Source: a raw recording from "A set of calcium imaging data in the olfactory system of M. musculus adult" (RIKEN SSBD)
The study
Two-photon GCaMP imaging in living adult mice of sensory neuron cell bodies, their axon terminals in olfactory bulb glomeruli, and mitral/tufted cells. The collection was made to compare activity during nasal airflow (natural breathing, artificial sniffing or continuous flow) and during odors at several dilutions.

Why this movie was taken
It is one odor trial of many, valeraldehyde 1:100 (dilution inferred from the file name), in a tracheotomized mouse with artificial sniffing, one cycle per 0.6 s (inferred). GCaMP3 (brighter when calcium rises) is in mitral/tufted cells, here probably dendrites in glomeruli (inferred). Both panels show the same 509 x 509 µm field, 1.99 µm per pixel. Left: fluorescence. Right: dF/F against the mean of 48-53 s; black no change, red to yellow to white increase, blue to cyan decrease. 88 frames, 0.429 s apart, cover 39.9-77.3 s of an 81 s recording. Stimulus times are not recorded; odor onset near 55 s is inferred, offset unknown. A 3-frame running mean and spatial smoothing blur fast or fine events; single sniffs are not resolved, and flicker or banding may be aliasing. Motion and bleaching are not corrected.

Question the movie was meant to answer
Does mitral/tufted cell calcium change around the odor, and if so where, when and in which direction?

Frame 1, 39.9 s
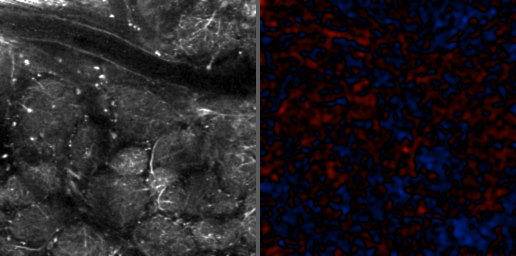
This is the glomerular layer of the olfactory bulb, where mitral and tufted cells receive their input. Each rounded, finely textured territory is probably one glomerulus, filled with GCaMP3-labelled dendritic tufts. One tuft beside the large blood vessel, which is dark because it lacks the sensor, branches clearly, and a thick dendrite curves between glomeruli deeper in the field. The darker gaps probably hold unlabelled juxtaglomerular cells and small vessels.

From other work, sensory neurons expressing the same odorant receptor converge on one or a few glomeruli and release glutamate onto these tufts, while periglomerular and short-axon cells supply inhibition within and between glomeruli. An odor can therefore raise calcium in some glomeruli and lower it in others. Airflow alone can also drive the pathway, because sensory neurons respond to mechanical pressure, so artificial sniffing provides a rhythmic background. The trial asks how valeraldehyde changes that activity.

The network is now probably at its pre-odor baseline: dF/F is weak and mostly fine-grained, with no strongly activated glomerulus. Two weak decreases, beside the curved dendrite and near the lower edge, roughly match glomeruli, suggesting slightly lower calcium than in the later reference period. The faint increase along the dendrite could be calcium or slight tissue movement.

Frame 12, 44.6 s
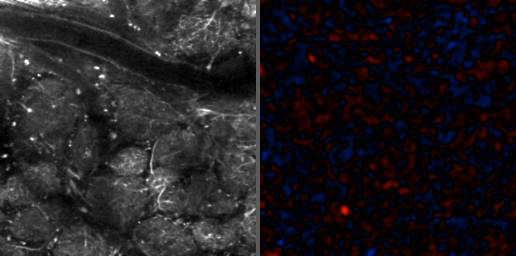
The network is still in its probable pre-odor state, with one local event. A compact calcium rise, roughly the size of a cell body, starts near 41 s in the dim gap beside the large central glomerulus, peaks at about +45% near 43.3 s, stays in place and is weaker by 44.6 s. It may be a burst of firing in a labelled juxtaglomerular cell, but the identity is a guess. External tufted cells burst a few times per second in slices (PMC5776129), so a single smooth rise over seconds would need a period of faster bursting, not one burst. The same spot brightens at nearly the same time in two other valeraldehyde trials, so the event seems tied to trial timing, or to a slow rhythm in fixed phase, and is not simply random. The neighbouring tufts do not rise with it, so it does not look like shared sensory input, and the tissue shifts far less than 1 µm, so movement is unlikely.

The glomeruli only waver. Tufts beside the curved dendrite dip, recover and dip again, and the small bright oval glomerulus dips near 43 s and recovers. The decreases in my first note are therefore better read as fluctuations than as a steady lower level, perhaps aliased sniff-driven activity.

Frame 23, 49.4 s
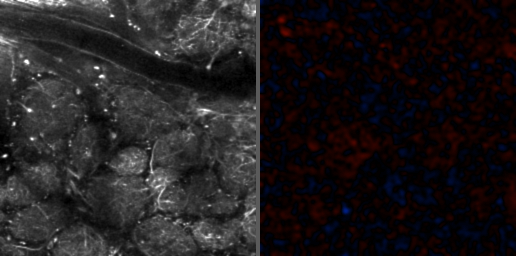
The juxtaglomerular event is over, and glomerular calcium is pulsing weakly with the sniffs, with no strong odor-like response. The compact rise fades by 45.5 s and is nearly gone by 46.3 s; lasting about five seconds without moving, it fits a period of raised firing better than a tissue shift. The spot ends slightly below its 48-53 s mean, so that cell may brighten again later in the window.

Neighbouring glomeruli waver out of step. The large glomerulus left of the elongated one rises weakly at 45.5-46.3 s while the elongated one dips, and part of the large central glomerulus dips from 46.3 s to about 48.5 s; these shifts are close to noise. In the oval glomerulus, the tuft at the end of the curved dendrite, the territory right of it and the lower-right glomerulus, however, a rhythm returns about every 1.5 s, the alias expected of a 0.6 s sniff at this frame interval. It amounts to roughly 12-20% once the averaging is undone, against 1-3% in the branching tuft and inside the vessel. Airflow therefore probably drives these glomeruli on each sniff before any odor, while the elongated one barely follows.

The signal then appears slightly low across the field and slightly high at 49.4 s. The sensor-free vessel swings the same way, so this is probably illumination or detector drift, not calcium. The flicker shrinks partly because these frames belong to their own reference.

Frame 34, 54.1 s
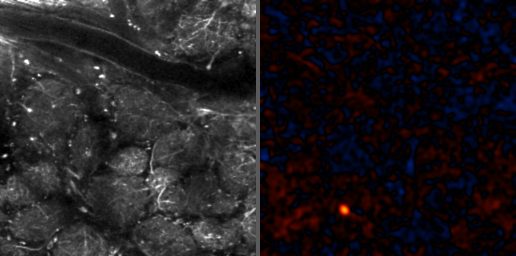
The same juxtaglomerular cell is active again, while the glomeruli still show no clear odor response. The compact spot beside the large central glomerulus stays slightly below reference until 50.2 s, turns positive by 51.9 s and climbs to about +55% by 54.1 s, the strongest signal in the field. Its earlier low value now makes sense, because the reference includes the start of this rise. A climb of over two seconds outlasts the temporal smoothing, so calcium is probably accumulating over repeated spikes or bursts. The rise returns about ten seconds after the first event, at the same spot. Two other trials show a rise here that also begins between about 51 and 53 s, so a rhythm or cue tied to the trial is likelier than purely spontaneous firing. It begins before the inferred odor onset, so odor need not have triggered it, though that timing is uncertain.

Tufts near the curved dendrite rise weakly at 51.1 s and lose it by 51.9 s, so this is still flicker, probably part of the sniff-locked rhythm. The lower-left glomeruli are faintly raised at 54.1 s, too weakly to call a response. The thin decrease along the dendrite is also slight; the tissue has hardly moved, so it is probably a small calcium fluctuation or noise.

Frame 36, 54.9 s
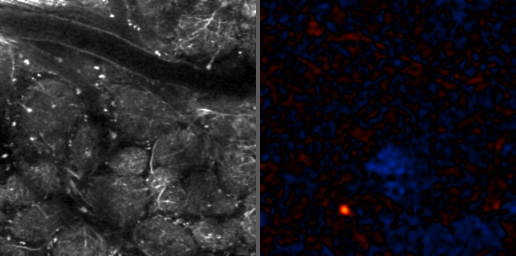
The glomeruli remain in their pre-odor state, with one brief dip. The small bright oval glomerulus drops below reference at 54.5 s and reaches about -10% at 54.9 s, across most of its territory, when the adjoining edge of the large central glomerulus and the two glomeruli near the lower edge are also weakly low. A fall filling a whole glomerulus suggests that its tufts briefly lost shared drive or gained inhibition. The timing is close to the inferred odor onset, but two other trials of the same odor show little or no fall in this glomerulus at this moment (-4% and +1%). It also pulses strongly with the sniffs and dipped near 43 s, so a chance low point in that activity is likelier than odor suppression. The lower-edge decreases are only a few percent, close to earlier scatter, and in the other trials the larger of these glomeruli is instead beginning to rise.

The juxtaglomerular cell stays active but slightly weaker, and does not join the fall. The faint lower-left rise has gone, confirming it as flicker; the thin decrease along the dendrite also fades.

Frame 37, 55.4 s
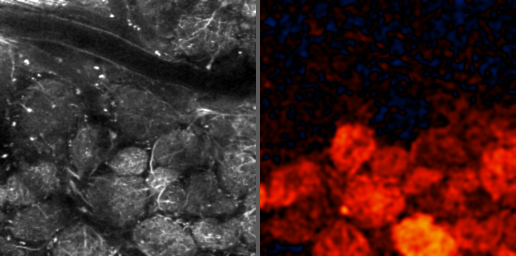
The mitral/tufted network has switched into a broad excitatory response, probably the start of the valeraldehyde response. Calcium rises across most glomeruli in the lower half of the field, by about 10-45%, and raw fluorescence brightens too. Two other trials start their rise within about a frame of this moment, so the jump is tied to the trial and not to chance activity. The rise is uneven: strongest in the large glomerulus near the lower edge, strong in the elongated, large central and far-right ones, and weaker in the oval glomerulus and beside the curved dendrite. It follows glomerular outlines, with darker gaps between, as expected if sensory axons release glutamate onto tufts in each glomerulus. A 1:100 dilution could plausibly recruit many receptor types. Because each shown frame averages three, this probably holds only about a third of the first jump.

Glomeruli nearer the large vessel, including the branching tuft, remain flat. They may be insensitive, or the line scan may have passed them before onset; later frames can decide. The juxtaglomerular spot persists without a matching jump.

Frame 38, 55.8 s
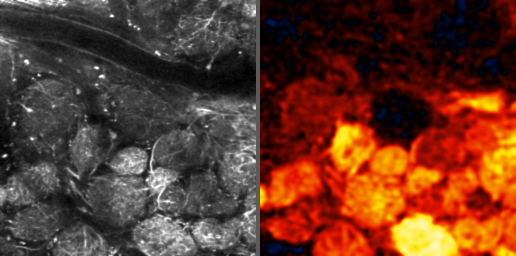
The excitatory response is spreading up the field and is clearly selective. Calcium reads higher in nearly every tuft that rose at 55.4 s: the large lower-edge glomerulus still leads, the elongated and far-right ones are strong, and the oval one, weak before, catches up with the large central glomerulus. Much of this growth is temporal averaging. With that undone, the oval, large central and lower-right glomeruli and the tuft at the end of the curved dendrite reach most of their height within one frame, under half a second, as expected of an abrupt, synchronous volley from sensory axons. The elongated glomerulus and the upper far-right tufts truly climb over two frames, so their drive builds more slowly or their start was caught mid-scan.

A fibrous strip below the vessel's right end goes from nearly flat to strong, and the large left glomerulus rises weakly. Line-scan timing therefore probably explains part of their earlier silence. The strip's fibres brighten without measurable tissue movement, and the same strip responds in two other trials, so this is probably calcium in dendrites.

The dim glomerulus just above the oval one stays flat while tissue on the same scan lines responds, so it probably receives little valeraldehyde input, or inhibition cancels it. The branching tuft beyond the vessel also shows no clear rise. The juxtaglomerular spot can no longer be told apart from the active tufts beside it.

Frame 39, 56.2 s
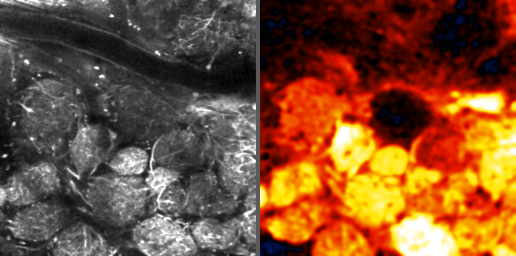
The averaged response is still rising, but most lower glomeruli have already reached their plateau, while the large left and lower-left ones are still being recruited. Calcium in the large left glomerulus goes from faint to moderate across the whole territory, as expected if its tufts share sensory input. It remains well below the elongated glomerulus even on shared scan lines, and rises over two to three frames here and in two other trials, so weaker or slower drive probably contributes to its late appearance, not scan timing alone. The larger lower-left glomerulus also builds slowly.

The lower-edge glomerulus reaches the top of the display range, followed by part of the elongated one. The oval and large central glomeruli also read higher, but once the three-frame averaging is undone they have levelled off since 55.8 s. Their sensory drive therefore arrived almost at once, with little sign of further summation. In the elongated glomerulus the upper part leads, suggesting that its tufts are not equally active.

The dim glomerulus above the oval one stays near reference while active tissue surrounds it, strengthening the case for selectivity. The tuft territory right of the curved dendrite rises only modestly, and the branching tuft beyond the vessel still shows no clear response.

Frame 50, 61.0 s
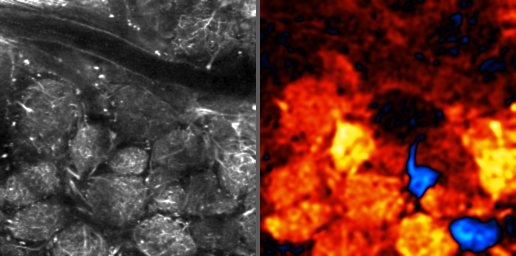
Valeraldehyde now divides the network: most responding glomeruli stay raised but decline, while two units swing from excitation to deep suppression. The curved dendrite and the small tuft at its end, and the glomerulus right of the large lower-edge one, are raised at 56.2 s, drop from 56.6 s, and cross reference by about 57.5 s in the tuft and lower-right glomerulus and 58.3 s in the dendrite; all are still low at 61.0 s (about -20 to -30%). Two other trials repeat this almost exactly. Both units also dim in raw fluorescence, while immediate neighbours stay raised, so tissue movement is unlikely. Before the odor both pulsed with the sniffs, and this rhythm fades with the fall, almost to noise in the lower-right glomerulus. Their resting calcium was thus at least partly airflow-driven, and that drive is now lost or blocked. In other work inhibited juxtaglomerular responses were attributed to the glomerular network, not to quieter sensory neurons (PMC3578271), so inhibition from periglomerular or short-axon cells is a good candidate, but not shown here. The dendrite and tuft fall nearly together, so they probably belong to one cell or a few sister cells.

Excitation peaks around 56-57 s. The oval glomerulus and vessel-side strip fade most, while the elongated and far-right glomeruli persist and now pulse strongly with the sniffs, so each sniff probably still delivers odor drive there. The dim glomerulus above the oval one remains near reference.

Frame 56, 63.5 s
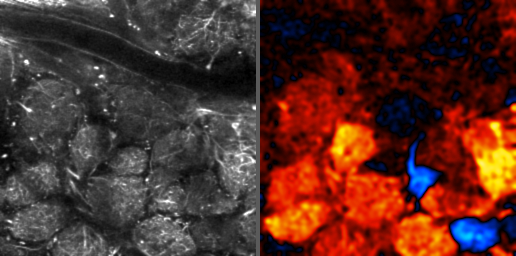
The mitral/tufted response is winding down gradually and unevenly, while suppression holds. Calcium falls steadily in the elongated, large left and lower-edge glomeruli, but the far-right and a lower-left glomerulus stay nearly as high. In other work GCaMP3 signals usually decay within about a second of firing ending, so this slow fade suggests continuing but weakening drive, probably through receptor adaptation, presynaptic inhibition of sensory axons or falling odor. Unequal rates make one synchronous shut-off less likely.

The oval glomerulus, among the strong early responders, is now back near reference, with its lower-left edge slightly below: a transient response beside sustained ones.

The curved dendrite with its tuft and the lower-right glomerulus stay deeply low without recovery, even as nearby excitation wanes. Their inhibition may be self-sustaining, or their tonic firing may be silenced and calcium at its floor.

The dim glomerulus above the oval one slips weakly below reference across most of its territory, hinting at mild inhibition; tissue along the vessel also dips, so bleaching or baseline drift could contribute.

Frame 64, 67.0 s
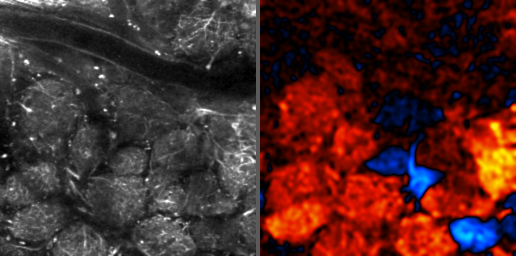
The oval glomerulus now turns from excitation to suppression. Near reference at 63.5 s, its calcium falls first along the lower-left side, then across the whole territory, and is about -13% by 67.0 s. My "transient response" label is therefore incomplete: this unit is biphasic. Two other trials repeat the slide, to differing depth. Unlike the abrupt fall in the curved dendrite, it is slow, and the glomerulus still pulses with the sniffs while it is low. It has therefore not lost its sniff-driven input; accumulating inhibition, or receptor adaptation that weakens the odor drive, lowers the level around which it pulses. The large central glomerulus alongside stays raised, so bleaching or movement is an unlikely cause.

The elongated glomerulus fades steadily to a weak rise, while the far-right one stays strong and the large left one, recruited late and weakly, roughly holds. A lower-left glomerulus drops after 64.0 s and partly recovers at 67.0 s, perhaps only flicker. Such different time courses still argue against a single shut-off.

The dim glomerulus above the oval one is now low across a wider area, making weak, delayed inhibition more plausible. The curved dendrite with its tuft and the lower-right glomerulus remain deeply suppressed.

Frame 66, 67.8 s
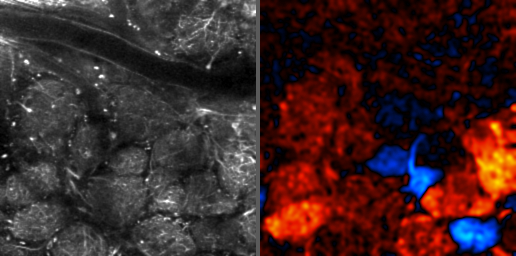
Several excited glomeruli lose calcium together, faster than the earlier fade, probably because odor input is ending. The large central glomerulus, still raised at 67.0 s, falls at 67.4 s and is only faintly above reference by 67.8 s. The elongated, large left and two lower-edge glomeruli weaken at the same time, the upper far-right tufts begin to fall, and the territory right of the curved dendrite slips to reference. The large left glomerulus therefore no longer holds its response.

A shared fall within a second fits GCaMP3 decay after drive drops. Two other trials show it at almost the same time, about 12 s after onset, so it is set by the trial, and odor offset is likelier than a chance trough of aliased sniff-driven activity; no valve time confirms it. The lower far-right tufts, a glomerulus in the lower left and the one beside the suppressed tuft stay fairly strong, so bleaching or a focus shift is unlikely. Those units may still receive sensory input, or sustain firing within the glomerulus.

The oval glomerulus deepens slightly while the dendrite with its tuft and the lower-right glomerulus stay suppressed, so fading neighbours have not yet released them.

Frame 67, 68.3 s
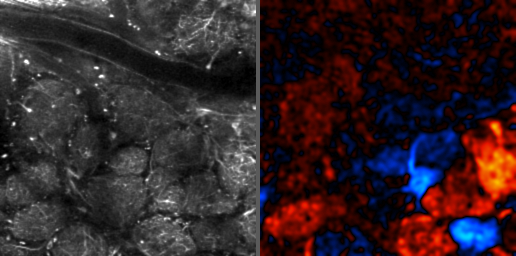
The mitral/tufted network is losing odor excitation further, and some units now overshoot into suppression. The territory right of the curved dendrite, near reference at 67.8 s, drops clearly below it across its whole outline. The left lower-edge glomerulus goes from weakly raised to partly low, and the large central and elongated ones are now patchy around reference.

The lower-left glomerulus I had called sustained also falls sharply, and the upper far-right tufts fall to roughly a third of their 67.0 s level, so the loss is reaching strong responders too. With no reversal since 67.4 s, and the same fall at this time in two other trials, odor offset is the likeliest cause. Calcium below reference suggests inhibition outlasting excitation, or adapted sensory axons no longer supplying even normal sniff-driven input.

The lower far-right tufts stay fairly strong and the large lower-edge glomerulus holds, so drive is not ending everywhere. The curved dendrite with its tuft and the lower-right glomerulus remain suppressed. The strip along the vessel also slips slightly below reference; the tissue has not moved measurably, so this is probably a small calcium undershoot.

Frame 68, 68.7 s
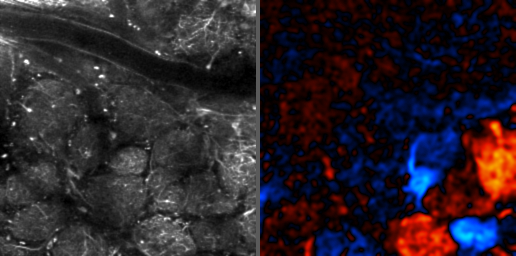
The network is still losing odor-driven excitation, but suppression has begun to lift in one unit and a few tufts turn upward. The oval glomerulus, clearly low at 68.3 s, returns most of the way to reference with only patchy decreases left. If odor drive is ending, its tufts may be released from inhibition or regaining the level around which they pulse with each sniff. The same recovery follows 67.4 s in two other trials, so aliased sniffing alone is unlikely.

Over the same interval, the larger lower-left glomerulus drops from clearly to faintly raised, and territory between the suppressed tuft and the far-right glomerulus fades too. Some units recovering upward while others fall argues against a field-wide baseline shift or bleaching.

The large lower-edge glomerulus rises again, from about 19% to 28%, and the upper far-right tufts stop falling, which could be the start of a rebound; the lower far-right tufts stay strong. Falling drive remains the better explanation for the rest. The curved dendrite, its tuft and the lower-right glomerulus show no release; the tuft is slightly lower than at 68.3 s.

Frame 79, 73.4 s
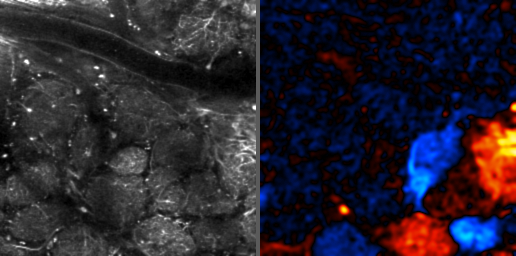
The network settles into a sparse late state, and part of it now rebounds: most odor excitation is gone, a few units stay suppressed, and some tufts brighten anew. The outer upper part of the far-right territory, which had fallen to about 15% at 68.3 s, climbs to over 70% by 73.4 s. It does so in two other trials too, so it is a second response following the presumed odor offset, not persistence of the first. Offset responses are known in juxtaglomerular cells and were ascribed to the glomerular network (PMC3578271); release from inhibition is a plausible cause here. The lower far-right tufts behave differently: they decline slowly while still pulsing with the sniffs, so sensory input, perhaps lingering odor, probably still drives them. The large lower-edge glomerulus stays near 30%, above its 67.8 s low.

The territory right of the curved dendrite falls deeper by 69.6 s and then holds near -20%, forming one continuous low region with the dendrite and its tuft. Its sniff rhythm vanishes too, so inhibition or loss of airflow drive outlasts the odor response. The lower-right glomerulus and the left lower-edge one also stay low. The oval glomerulus rises weakly at 69.6-70.9 s, then settles near reference, so its suppression has ended.

A compact rise beside the large central glomerulus builds from about 69 s and peaks near 72.5 s, probably the same juxtaglomerular cell again. Weak field-wide lowering may be baseline drift.

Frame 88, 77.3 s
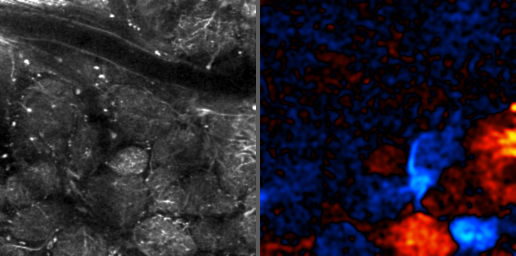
The late response is relaxing unevenly from both directions. The territory right of the curved dendrite recovers about halfway to reference, from about -20% at 74.2 s to -11%, while the dendrite and its tuft stay deeply low. They separate again from the continuous low region I described, so they are probably different cells or inputs that happened to be low together. The lower-right glomerulus also stays suppressed, about 20 s after its abrupt fall, consistent with inhibition or lost sniff-driven input that outlasts most of the excitation.

The far-right glomerulus loses calcium in its lower part, from about 40% to 15%, while its rebounding outer upper part declines only slightly, to about 60%. Either two neighbouring glomeruli or two sets of tufts are therefore active there, one probably ending a long odor response and the other sustaining its late one. The large lower-edge glomerulus climbs to about 45% near 76 s before easing, more than double its 67.8 s low, so its rebound is still developing. The oval glomerulus rises weakly again by 76.9 s, perhaps a low-frequency trace of its sniff pulsing or a small rebound.

The juxtaglomerular spot dims and is nearly gone by about 76.5 s, another event lasting several seconds. Part of the large central glomerulus becomes weakly low, near the noise level.

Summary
Sensory axons excite mitral/tufted dendrites in glomeruli, while local interneurons can inhibit them; GCaMP3 reports the resulting dendritic calcium. From 39.9 to 54.9 s there was no odor-like response, but several glomeruli pulsed weakly with the artificial sniffs, seen as an aliased 1.5 s rhythm, and one probable juxtaglomerular cell was active twice. At 55.4 s calcium rose across most glomeruli, abruptly in many, peaking around 56-57 s, probably through valeraldehyde-driven input. Within about three seconds of onset the curved dendrite with its tuft and the lower-right glomerulus had reversed from excitation to deep suppression, which lasted to 77.3 s. The other glomeruli faded at different rates, and the oval one slid below reference by 67.0 s.

Between about 67.4 and 69.6 s most glomeruli lost their remaining excitation together, the territory right of the curved dendrite became suppressed, and the oval glomerulus recovered. Odor offset probably falls here. The upper far-right tufts then climbed from about 15% to over 70%, and the large lower-edge glomerulus from below 20% to about 45%, while the lower far-right tufts declined slowly.

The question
The movie answers this largely, within its limits. Calcium clearly changes near the inferred odor onset. It rises from 55.4 s across most glomeruli below the large vessel. It falls strongly in the curved dendrite with its tuft and the lower-right glomerulus (61.0 and 67.8 s), later in the oval glomerulus (67.8 s), and after the presumed offset in the territory right of the dendrite. Some increases and decreases survive to 77.3 s. The branching tuft beyond the vessel shows no clear response, and the dim glomerulus above the oval one only a weak late decrease.

Two other valeraldehyde trials of this field repeat the onset, the suppression, the fall near 67.5 s and the late rebounds at almost the same times, so these are not chance fluctuations. Tissue shifts stay below 1 µm, so movement does not explain them. Without recorded stimulus times or a blank trial, the movie cannot prove that valeraldehyde itself, and not a change in airflow, caused them.

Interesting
1. The units suppressed during the odor had pulsed with the sniffs beforehand, and the rhythm falls almost to noise as they go low. The oval glomerulus, by contrast, keeps pulsing while low. Interneurons may block the airflow drive, or the drive itself may fail. I am confident of the decrease and fairly confident of the lost rhythm, unsure of the cause. Imaging sensory terminals in the same glomeruli, then blocking GABA receptors locally, would separate these; stopping airflow without odor would test whether airflow sets the resting level.

2. After about 68 s the upper far-right tufts and the large lower-edge glomerulus rise a second time while neighbours fall or stay low. This looks like an odor-off response, perhaps rebound from released inhibition. I am confident that it recurs across trials; the offset time is a guess. Varying odor duration with recorded valve times would show whether it follows offset.

3. A compact spot beside the large central glomerulus rises for several seconds, starting near 41, 51 and 69 s, and at similar times in the other two trials. It may be a labelled juxtaglomerular cell, but the repeated timing argues against purely spontaneous firing. Changes in airflow, a slow rhythm in fixed phase or a cue at trial start could set it. Trials with shifted start times and no odor, with targeted patch recording, would test this.

